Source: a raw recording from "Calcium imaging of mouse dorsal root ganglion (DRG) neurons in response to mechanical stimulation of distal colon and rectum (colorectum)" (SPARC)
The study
The authors keep colorectum, spinal nerves and T12 to S1 DRGs connected ex vivo in 32–34°C Krebs solution, stimulate the colorectum mechanically and then chemically, and image the ganglia to ask which sensory neurons respond and where they lie. VGLUT2-Cre mice crossed with Ai95D express GCaMP6f (brighter when calcium rises) in VGLUT2 neurons; only a small share of a ganglion's neurons serve the colon.

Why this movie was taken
One recording of many, made to collect responses by ganglion and stimulus; it was not chosen for what it shows. L1 DRG, female, 16.7 weeks, saline group. The stimulus, inferred from the file name, is probably graded colorectal distension (15 to 60 mmHg); onset times are not recorded. Widefield; 175 frames, about 0–35 s (timed from this mouse's other recordings), one kept in 12 of 2100, so brief events can be missed. Scale unknown. Top: fluorescence, reduced in size. Bottom: same field, aligned, each spot's rise over baseline relative to its surroundings (black none, white 4%), lightly smoothed. It hides whole-field changes; movement, focus shifts or debris can light it up, and rings or crescents are probably dust.

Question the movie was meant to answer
Do any neurons in this ganglion change calcium during the recording, and if so which and when?

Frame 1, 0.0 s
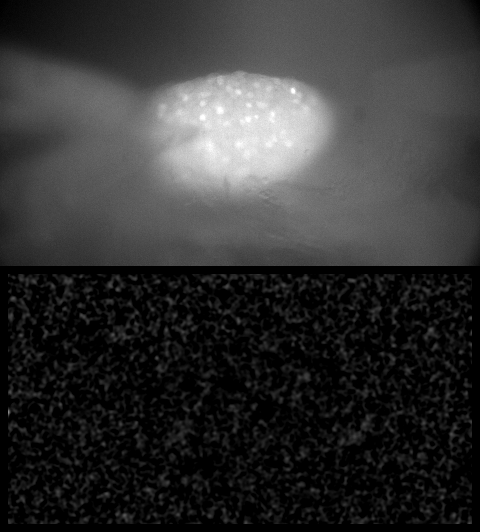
This L1 dorsal root ganglion is a cluster of sensory cell bodies, each with one axon that splits into a branch to the periphery and a branch to the spinal cord. Colonic afferents that reach upper lumbar ganglia are known to travel in the lumbar splanchnic nerves [PMC6288476]. When distension stretches their endings in the gut wall, mechanically gated channels depolarise them and spikes travel toward the cord. Spikes that also invade the soma open voltage-gated calcium channels, and GCaMP6f brightens as calcium enters. The experiment, probably graded distension, asks which VGLUT2-lineage somata report that input; few should, because most neurons here serve skin, muscle or other organs.

At the start the ganglion looks almost quiet. Dozens of round somata stand out near its surface, sharpest along the upper margin, over a haze from deeper, out-of-focus cells, while the flanking tissue, probably nerve or root, is dim. A few somata are much brighter than their neighbours, but one frame cannot separate high reporter expression from raised resting calcium, so brightness alone is not a response. The rise map is mostly fine noise across ganglion and surroundings alike. One soma near the end of the ganglion with the brightest cell is about 0.6% above its surroundings, too little in one noisy frame to call activity.

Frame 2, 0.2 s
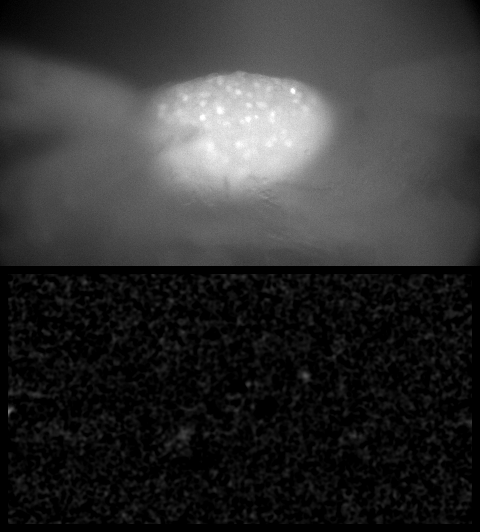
One soma near the end of the ganglion with the brightest cell is raising its calcium. A compact spot in the rise map coincides with a round cell body there and grows from about 0.6% to 1% above its surroundings since the start. The background noise also drops between these frames, but the soma brightens in the fluorescence too, so the rise is not just easier to see. A few spikes invading this soma would explain it; nothing yet links it to the colon. A second, fainter point over a soma in the middle of the ganglion is barely above noise.

The diffuse patch at the blurred lower margin is broader than a cell. The ganglion does not move sideways here, so a small focus change or a buried cell could produce it. The other somata show no detectable change, so there is no sign of coordinated recruitment.

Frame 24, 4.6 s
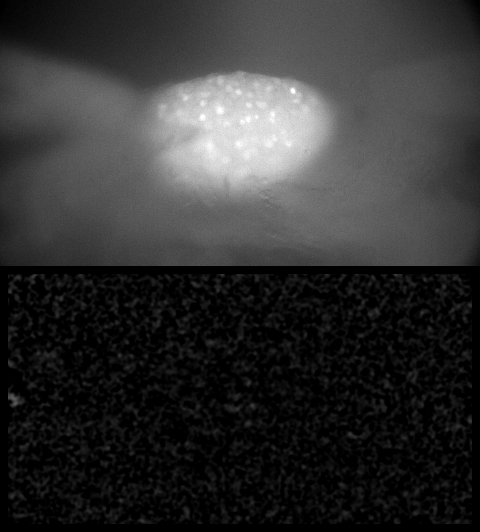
The soma near the brightest cell completes a calcium transient. Its signal climbs to about 1.4% above its surroundings at 0.6 s, still holds two thirds of that at 1.6 s and one third at 2.4 s, and is lost in noise by about 3.2 s. A rise within half a second and a slower fall would fit a few spikes followed by pumps and exchangers clearing calcium; in other ganglia imaged this way GCaMP6f returns to baseline within 1 to 2 s of firing [PMC6513768]. The same cell body brightens more strongly in two other recordings of this ganglion, so it is very probably an active neuron. The diffuse patch at the lower margin fades sooner, so settling or a focus shift is a weaker explanation. Nothing ties the cell to the colon.

A small, resolved soma in the middle of the ganglion also brightens faintly from about 3.4 to 4.2 s, then drops back. The fainter mid-ganglion points persist at about half a percent without a clear rise and fall, so they do not read as firing. By 4.6 s no soma stands clearly above baseline, and the remaining flicker lies at the image border, outside the ganglion.

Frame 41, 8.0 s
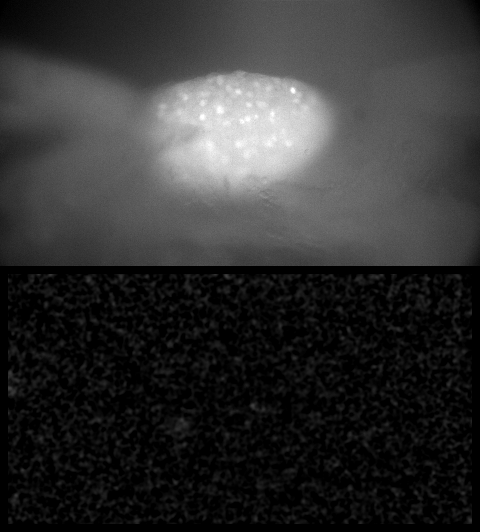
The small, resolved soma in the middle of the ganglion raises its calcium briefly. A compact point over it appears at about 5.0 s, reaches nearly 1% above its surroundings at 5.6 s and is gone soon after 6.0 s, larger than its flicker near 3.6 s. A short burst of spikes could do this, but so could a slow wander in calcium, because the cell then dims below its usual level by 7.4 s.

A second, deeper neuron may also be active, though the evidence is weak. In the blurred part of the ganglion, on the side away from the brightest cell, a soft patch is barely detectable at 7.4 s and clearer at 8.0 s. It is broader than the sharp surface somata and matches no resolved cell, as expected if light from a soma below the focal plane is spread by tissue. A small focus change could look similar.

Other faint mid-ganglion points recur throughout, one over a resolved soma around 6.8 s. Their flickering, without a clear climb and decay, does not yet show firing. The remaining visible somata stay at baseline, with no coordinated recruitment.

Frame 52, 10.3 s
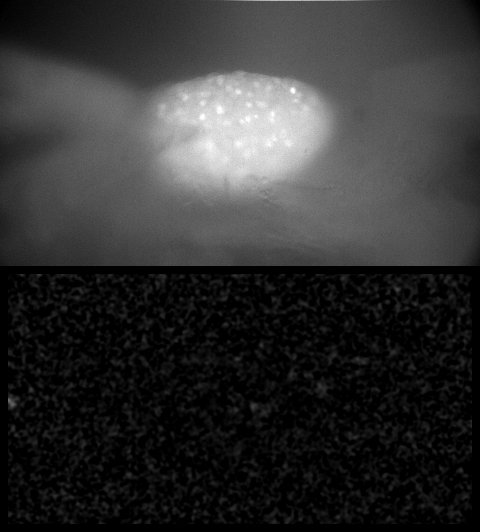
The neuron near the brightest cell, active in the first seconds, gives a second, smaller transient. It brightens within a few tenths of a second at 8.2 s, by about 0.6%, and fades by about 9.6 s, as a few spikes followed by calcium clearance would do.

The possible deep neuron does not sustain its signal: the soft patch lasts through 8.4 s, is almost gone by 8.9 s and absent at 9.3 s. Rising and fading within roughly 1.5 s could fit a few spikes in a buried soma, but a brief focus change would look much the same.

From about 9 s another faint patch appears at the ganglion end nearest the brightest cell, by the blurred border. No sharp soma is visible beneath it here, yet a second recording of this ganglion, probably at another depth, shows a neuron at this same place raising its calcium strongly. A buried soma is therefore more likely than a shift of the bright edge.

The mid-ganglion points keep recurring without climbing, which argues against a spike burst there. There is no broad recruitment.

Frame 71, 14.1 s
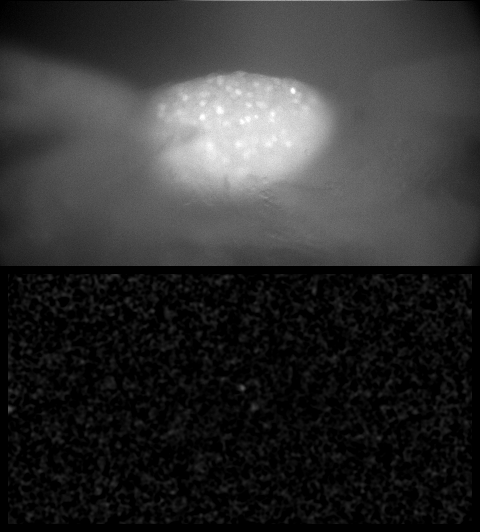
The small, resolved soma in the middle of the ganglion, which flickered at 3.6 and 5.6 s, now holds a longer rise in calcium. A compact signal builds over it from about 11.4 s, peaks near 1.5% above its surroundings at 13.3 s and is down to about 1% by 14.1 s. A rise of about three seconds confined to one cell body, while equally sharp neighbours stay at baseline, cannot be a tissue shift, which should affect several cells. The climb takes about two seconds with no sharp step. In other ganglia imaged this way a single spike lifts GCaMP6f by more than 3% within 0.2 s [PMC6513768], so low-rate spiking diluted by haze or a slow calcium drift are both possible. Nothing yet ties it to the colon.

The weaker mid-ganglion point nearby persists without a clear climb, so it remains unconvincing. The patch at the end nearest the brightest cell strengthens to nearly 1% at about 11 s and mostly fades by 13 s, a life of about four seconds that suits continued firing in a buried soma. No wider recruitment is visible.

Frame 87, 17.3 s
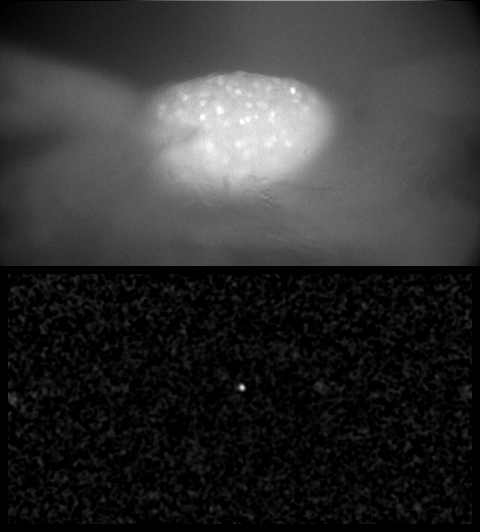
One neuron in the middle of the ganglion now almost certainly has raised calcium. The small, resolved soma that gave a weaker signal at 11.4 to 14.1 s falls back to near baseline by 15.1 s. It starts up again at 15.3 s, passes its earlier peak by 15.7 s and stays high from 16.3 to 17.3 s, at about 2.3% above its surroundings. The signal stays confined to this soma while sharp neighbours remain at baseline, which argues against movement or a focus shift. Because GCaMP6f in these somata returns to baseline within 1 to 2 s of firing [PMC6513768], a rise held this long probably needs repeated spikes to keep calcium entering. No separate spikes stand out, so firing is inferred rather than seen.

Renewed activity could reflect an afferent driven by distension, but spontaneous activity or input from another organ would look similar without the stimulus time. The same cell also waxes and wanes in a mucosal-shear recording of this ganglion, which favours activity of its own. The weaker mid-ganglion point nearby fades. Near the brightest cell, the neuron active at 0.6 s and the patch at the border flicker faintly around 17 s.

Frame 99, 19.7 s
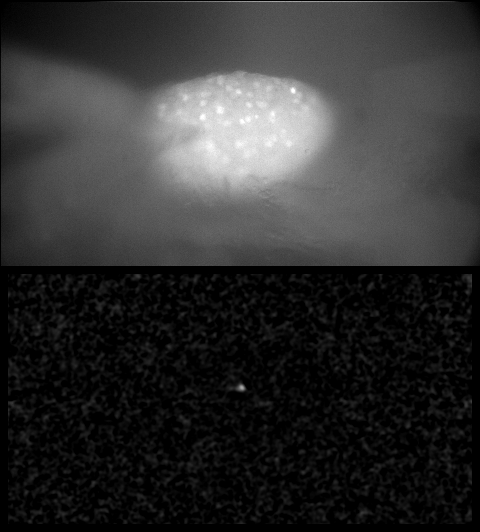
The mid-ganglion neuron keeps its calcium raised throughout this interval, so the second episode has now lasted more than four seconds from its start at 15.3 s. GCaMP6f would have lost most of a single burst's signal by now, so continued spiking probably keeps calcium entering about as fast as pumps and exchangers clear it. The level sinks slowly from about 2.3% to 1.8% by 19.7 s. At that frame the signal is also slightly smeared to one side as the tissue begins to shift, so its exact level is less certain.

A second neuron joins briefly. The soma near the brightest cell that was active at 0.6 s and 8.2 s brightens sharply at 17.7 s, to about 1% above its surroundings, and fades by about 19.3 s. This is again what a few spikes and calcium clearance would give, over the same resolved cell body. The faint patch at the nearby border, present until about 17.4 s, is a separate place, so this is two sources rather than one patch moving with the tissue. Two or three visible cells are active, and the rest stay at baseline.

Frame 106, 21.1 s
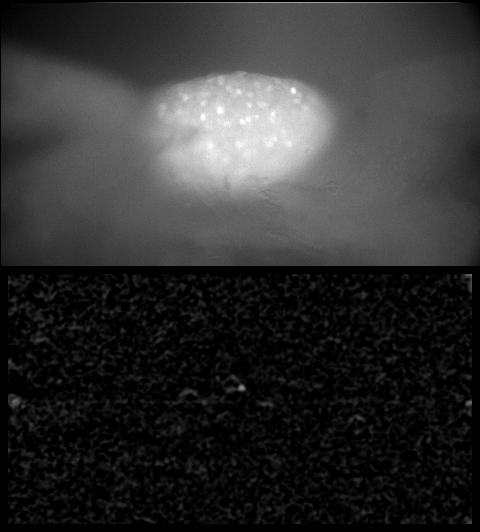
The mid-ganglion neuron still holds raised calcium, now almost six seconds after this episode began at 15.3 s. Its compact signal stays over the same soma at about 1.4 to 1.6%, so calcium entry probably continues, perhaps at a lower rate.

The ganglion has also shifted: from 19.7 to 19.9 s, thin arcs appear beside this soma and elsewhere, along with signal at the image borders, as fixed dust would produce after alignment. The smear at 19.7 s was the start of such an arc. The soma had been bright for four seconds before the tissue moved, so the shift did not create its signal. A second distension recording of this ganglion shows abrupt shifts of this kind and two mucosal-shear recordings show none, so pressure in the colorectum pulling on the attached nerves is the likely cause.

Two soft patches at the blurred lower edge, clearest at 20.3 to 20.5 s, fade by 21.1 s without a resolved soma. One lies where the 8.0 s patch lay. The shift could explain it, but the same region also brightens in a shear recording whose tissue stays still, so a buried neuron remains possible.

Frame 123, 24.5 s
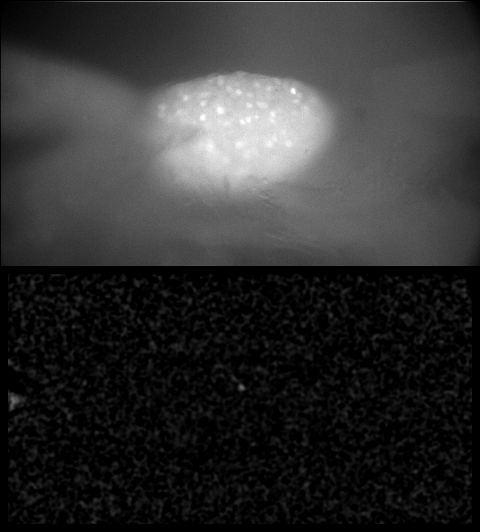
The mid-ganglion neuron still holds raised calcium at 24.5 s, about nine seconds after this episode began at 15.3 s, but at about 1.1%, half its 16.3 to 17.3 s peak. One burst would have decayed long before this, so the neuron probably keeps firing, now more slowly.

The tissue shift helps to test this. The arcs persist to about 24.1 s, then nearly all disappear by 24.5 s as the ganglion moves back. The compact signal over the soma survives, so displacement alone did not create it. It did drop as the arcs vanished, however, so the shift may have inflated the earlier level.

The displacement was held for about 4.6 s. The published protocol for this kind of preparation uses 5 s pressure steps [PMC6513768], so one distension step probably pulled on the ganglion and then released it. The neuron's calcium had risen more than four seconds before that step, and its level did not climb when the step began. This argues against a simple response to it. A slowly adapting stretch afferent is also less likely in this ganglion, because muscular afferents in the splanchnic pathway are uncommon and adapt faster than pelvic ones [PMC6288476].

No other resolved soma clearly joins.

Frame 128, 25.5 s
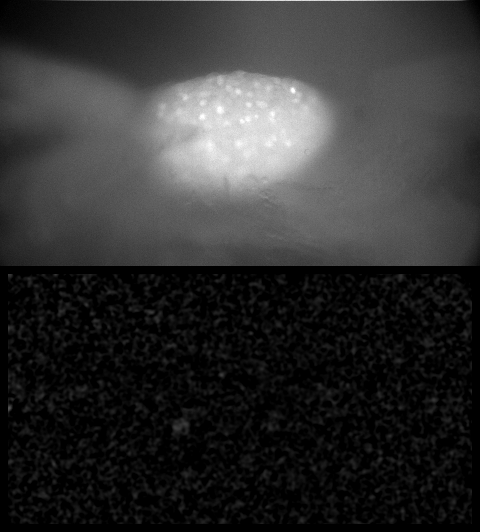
The mid-ganglion neuron has let its calcium fall close to baseline. Its compact signal shrinks from about 1.1% at 24.5 s to 0.7% at 25.3 s and 0.3% at 25.5 s, while the soma itself stays in focus. A fall of this speed is what GCaMP6f should show once spikes slow or cease and pumps clear the calcium. It ends about a second after the tissue moved back. The cell is still brighter than it was near 10 s, so it may not be fully silent.

As that cell quietens, two other signals begin. A soft patch appears in the blurred region away from the brightest cell, hinted at by 24.9 s and clear from 25.1 to 25.5 s. It lies in the same region as the patches at 8.0 and 20.3 s, and its return without the dust arcs strengthens the deep-neuron reading, though no soma is resolved there. A fainter, compact point also starts in the lower, blurred half of the ganglion, toward the brightest-cell end, and reaches almost half a percent by 25.5 s. It is too weak to call yet.

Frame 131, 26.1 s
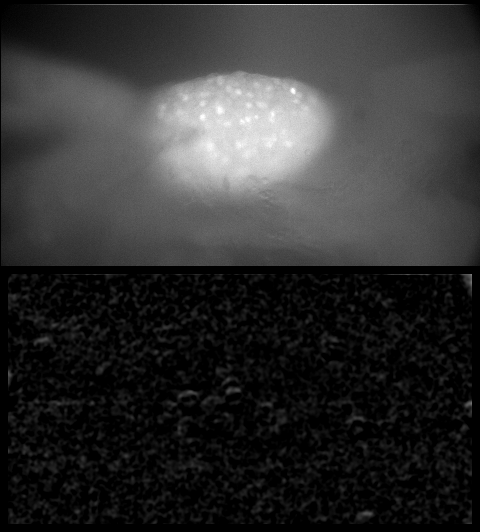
A second neuron may be starting to raise its calcium. The faint, compact point in the lower, blurred half of the ganglion, toward the brightest-cell end, reaches about 0.6% above its surroundings at 25.7 s and is still there at 25.9 s. It appeared before any arcs returned, so displaced dust does not explain it, although a slight tilt or focus change could brighten separate blurred areas at once.

The mid-ganglion neuron stays quiet through 25.9 s, so the calcium loaded during its long bout appears to have largely cleared. The possible deep neuron on the other side keeps its soft patch through 25.7 s, weakens by 25.9 s and is barely distinguishable at 26.1 s. A life of about one second would fit a few spikes in a buried soma.

By 26.1 s the ganglion has shifted again, abruptly, less than two seconds after it moved back. Arcs reappear at several places, as between 19.9 and 24.1 s, and they are not new responders. A further pressure step in the colorectum is the likely cause, because the other distension recording of this ganglion repeats this pair of shifts with nearly the same spacing.

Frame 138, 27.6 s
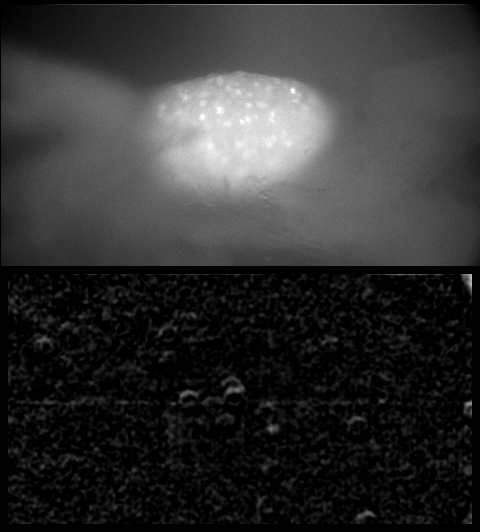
The second neuron keeps raising its calcium, though the moving tissue still makes it only a candidate. The compact point in the lower, blurred half of the ganglion, toward the brightest-cell end, climbs from about 0.4% at 26.1 s to 1.2% at 27.4 to 27.6 s, in the same place where it began before this shift. A climb over more than two seconds in a compact, filled shape would suit repeated spikes in a soma just below the focal plane. No sharp cell body lies there, and dust arcs are present, so displacement could add to it. If it survives when the arcs vanish, as the first neuron's signal did, firing becomes more likely.

The ganglion stays displaced throughout, further than in the first shift, as a stronger pressure step would produce. Arcs and straight streaks of fixed camera pattern show up together for this reason. The first mid-ganglion neuron brightens weakly again from about 26.5 s, to nearly 1% at 27.6 s, at the tip of an arc. Arc light contributes to this, so a small renewed rise is only possible. The resolved somata show no broad recruitment.

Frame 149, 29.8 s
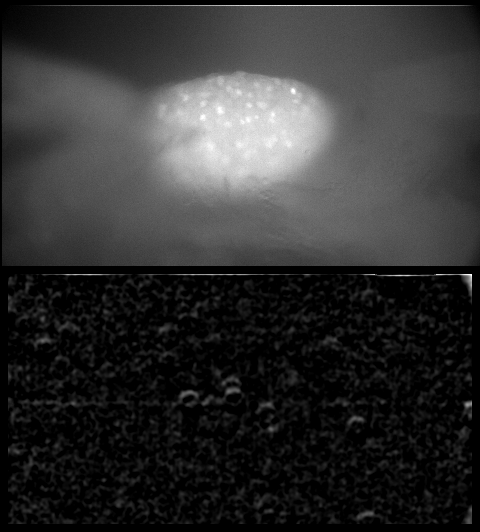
The second candidate neuron keeps most of its calcium signal. Its compact point dips from 1.2% to 0.9% at 28.0 s, recovers to 1.2% near 29.0 s, dips again to about 0.75% at 29.5 s and is back near 0.9% at 29.8 s. The displacement stays strong throughout, so the size of the shift does not explain this waxing and waning. Varying spike rates in a soma just below focus could. A small arc sits just beside the point, however, and the test I proposed, survival once the arcs vanish, has not happened yet.

The first mid-ganglion neuron probably has a small renewed rise of its own. Its signal peaks at about 1% at 27.8 s, then sinks to baseline by 29.8 s, even though the neighbouring arc does not fade and the displacement increases at about 28.6 s. Dust alone should not behave that way.

A soft patch toward the brightest-cell end at 29.8 s is barely above noise. The sustained displacement, now almost four seconds long, suits a held pressure step rather than a brief gut contraction.

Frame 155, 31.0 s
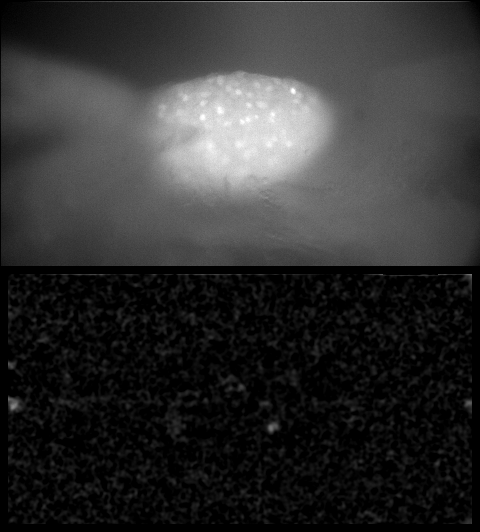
The second candidate neuron, in the lower, blurred half of the ganglion, has now passed the test I set: its compact signal survives when the dust arcs nearly vanish at 31.0 s. The signal holds near 1% through 30.4 s and climbs to about 1.4% at 31.0 s, as the ganglion moves back. Dust displaced by movement should fade with the arcs, so spiking that loads calcium into a soma just below focus is now the likelier reading. One continuing rise that began at about 25.1 s fits better than separate bouts. Firing is probable rather than proven, because no sharp soma lies there.

The displacement was held for about five seconds, as a pressure step would be. Because the cell's calcium started to rise about a second before that step, the step did not trigger it, though it could have added to it.

The first mid-ganglion neuron brightens again from about 30.5 s, to 0.8% at 31.0 s, as the arcs fade, so this weak rise is probably its own. A soft patch near the brightest-cell end peaks around 30.3 s and fades by 31.0 s, and a fainter one returns in the deep region away from it. Both lie close in time to the movement and remain ambiguous. There is no broad recruitment.

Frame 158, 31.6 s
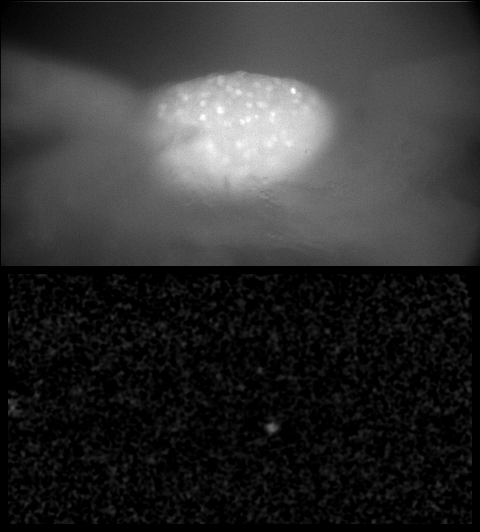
The second neuron, in the lower, blurred half of the ganglion, is now very probably firing. Its compact signal stays in place at 31.2 and 31.4 s, at about 1.6%, after the last dust arcs have disappeared, and is only slightly weaker at 31.6 s. It therefore includes a stretch when displaced dust no longer offers an explanation. The signal has not fallen with the end of the displacement, so it does not behave like an afferent that fires only while the gut is held stretched. The next second should show whether the calcium now clears. Nothing yet ties it to the colon.

The first mid-ganglion neuron still shows a weak, compact rise of about half a percent, now without arcs to imitate it, so it has become mildly active again. The two cells overlap here.

The soft patch in the deep region away from the brightest cell fades through 31.4 s and is lost by 31.6 s. The border signals weaken over the same time, so settling tissue explains it at least as well as a buried neuron.

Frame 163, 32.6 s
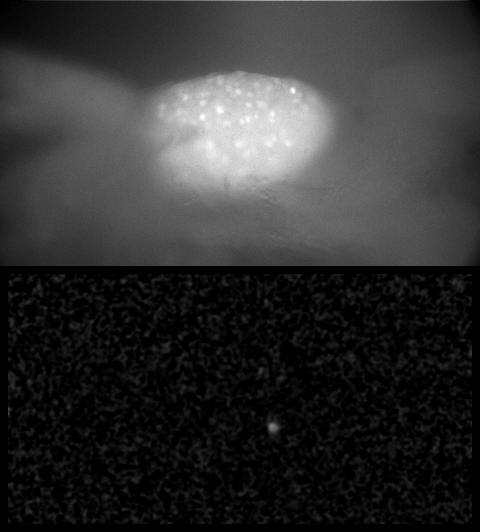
The second neuron, in the lower, blurred half of the ganglion, keeps its calcium raised, which answers the question left at 31.6 s. Its compact signal reaches about 1.8% at 32.0 to 32.2 s, its highest so far, and holds through 32.6 s, about a second and a half after the tissue moved back. GCaMP6f loaded by one short burst should have faded visibly by now, so repeated spikes probably keep calcium entering about as fast as pumps and exchangers clear it. No dust arcs return and the border signal dwindles while this spot stays put, so movement no longer explains it well. A small lasting focus change remains possible, but should brighten neighbouring somata too.

The first mid-ganglion neuron keeps its weak rise of about half a percent through 32.2 s, then returns to baseline by 32.6 s. The two cells therefore overlap for a time, but they peak many seconds apart, which suits independently active neurons better than two afferents driven together by one stimulus. Neither can be assigned to the colon. No other soma clearly joins.

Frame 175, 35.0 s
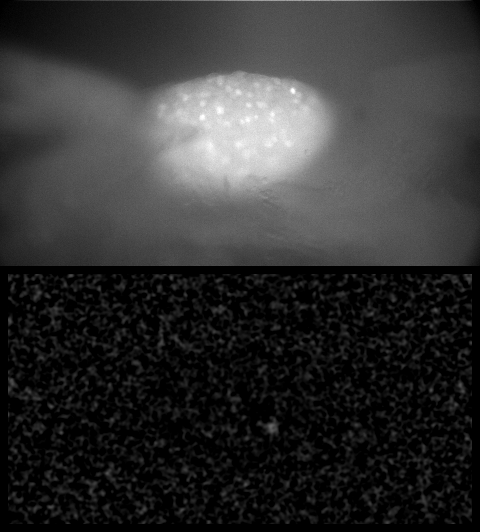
The second neuron, in the lower, blurred half of the ganglion, probably keeps firing nearly to the end of the recording. Its compact signal stays over the same place at about 1.6 to 1.7% through 34.6 s. It has now been raised for more than nine seconds since about 25.1 s, so one burst cannot explain it and calcium entry probably still balances clearance. At 35.0 s it looks weaker and ragged, but noise rises across the whole map there, as in the first frame, probably because smoothing has fewer neighbouring frames, so slowing is not established.

The first mid-ganglion neuron shows at most a brief flicker near 34 s, and no other soma joins.

Overall, one neuron almost certainly had raised calcium from 15.3 to about 25.5 s, with weaker rises before and after, and a second very probably from 25.1 s. A third, near the brightest cell, very probably gave short transients at 0.6, 8.2 and 17.7 s. The two long rises do not follow the two held tissue displacements, which probably mark distension steps: one began well before them, and the other outlasted the second by four seconds. Spontaneous activity therefore fits at least as well as colonic input.

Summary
Dorsal root ganglion neurons carry spikes from the periphery toward the cord. When spikes also invade the soma, calcium enters and GCaMP6f brightens. Here nearly all visible VGLUT2-lineage somata stayed at baseline.

One small, resolved mid-ganglion neuron waxed and waned throughout. It rose weakly near 3.6, 5.6 and 11.4–14.7 s, then strongly from 15.3 s, peaked at about 2.3% near 17 s, sank slowly and was close to baseline by 25.5 s. Weaker rises followed near 27.8 and 31–32 s. Repeated spiking probably sustained the long rise.

A second probable neuron, in the lower, blurred half of the ganglion, rose unevenly from about 25.1 s and held 1.6–1.8% from about 32 to 34.6 s. A third, near the brightest cell, gave short transients at 0.6, 8.2 and 17.7 s. A patch beside it at 9–13 s probably came from a buried neuron.

The ganglion was displaced at about 19.7–24.2 s and, further, at 25.9–30.9 s, producing dust arcs that imitate local signals. The signals of the first two cells outlasted the arcs. Brief patches in the deep region away from the brightest cell remain unconfirmed.

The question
The movie answers this partly. Yes, calcium changed: almost certainly in one mid-ganglion neuron (mainly 15.3 to about 25.5 s), and very probably in a second (from 25.1 s) and a third (0.6, 8.2 and 17.7 s). The 17.3 s frame shows the first best, because the signal sits on one soma while its neighbours stay at baseline. The 31.4–34.6 s frames show the second best, without arcs, although no sharp soma lies beneath it. The third is small here but lies on a resolved soma that brightens more strongly in two other recordings of this ganglion. Brief, deep or ganglion-wide responses could be missed. No stimulus times were recorded and neither long rise follows the displacements, so no cell can be assigned to distension or the colon.

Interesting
1. The two displacements may be a hidden record of the stimulus. Each lasted about 5 s, the second was larger, and a similar pair appears in another distension recording of this ganglion but not in two mucosal-shear recordings. The published protocol for this kind of preparation uses 5 s steps of 15, 30, 45 and 60 mmHg [PMC6513768], so these are probably the two strongest. I am fairly confident of this. Logging pressure with the images would settle it.

2. The first neuron's long rise began more than four seconds before the first clear displacement and its later rises were weak during the larger one. It also wanders in a shear recording. Its activity is probably its own rather than a stretch response; splanchnic muscular afferents are uncommon and adapt faster than pelvic ones [PMC6288476]. The rise shows no separate spikes, so slow calcium release, for example from mitochondria, is another possibility. Blocking spikes in the nerve with lidocaine, which silenced spontaneous calcium signals in other ganglia [PMC11017743], would test this.

3. The patch at 9–13 s near the brightest-cell end lies where another distension recording of this ganglion shows a strong response at about 6–11 s. It could be a deep colonic afferent answering an early, weak pressure step, but then it should also answer the stronger ones, and it did not clearly do so. Confidence is low. Repeating the steps in random order, with confocal or two-photon imaging through depth, would decide.

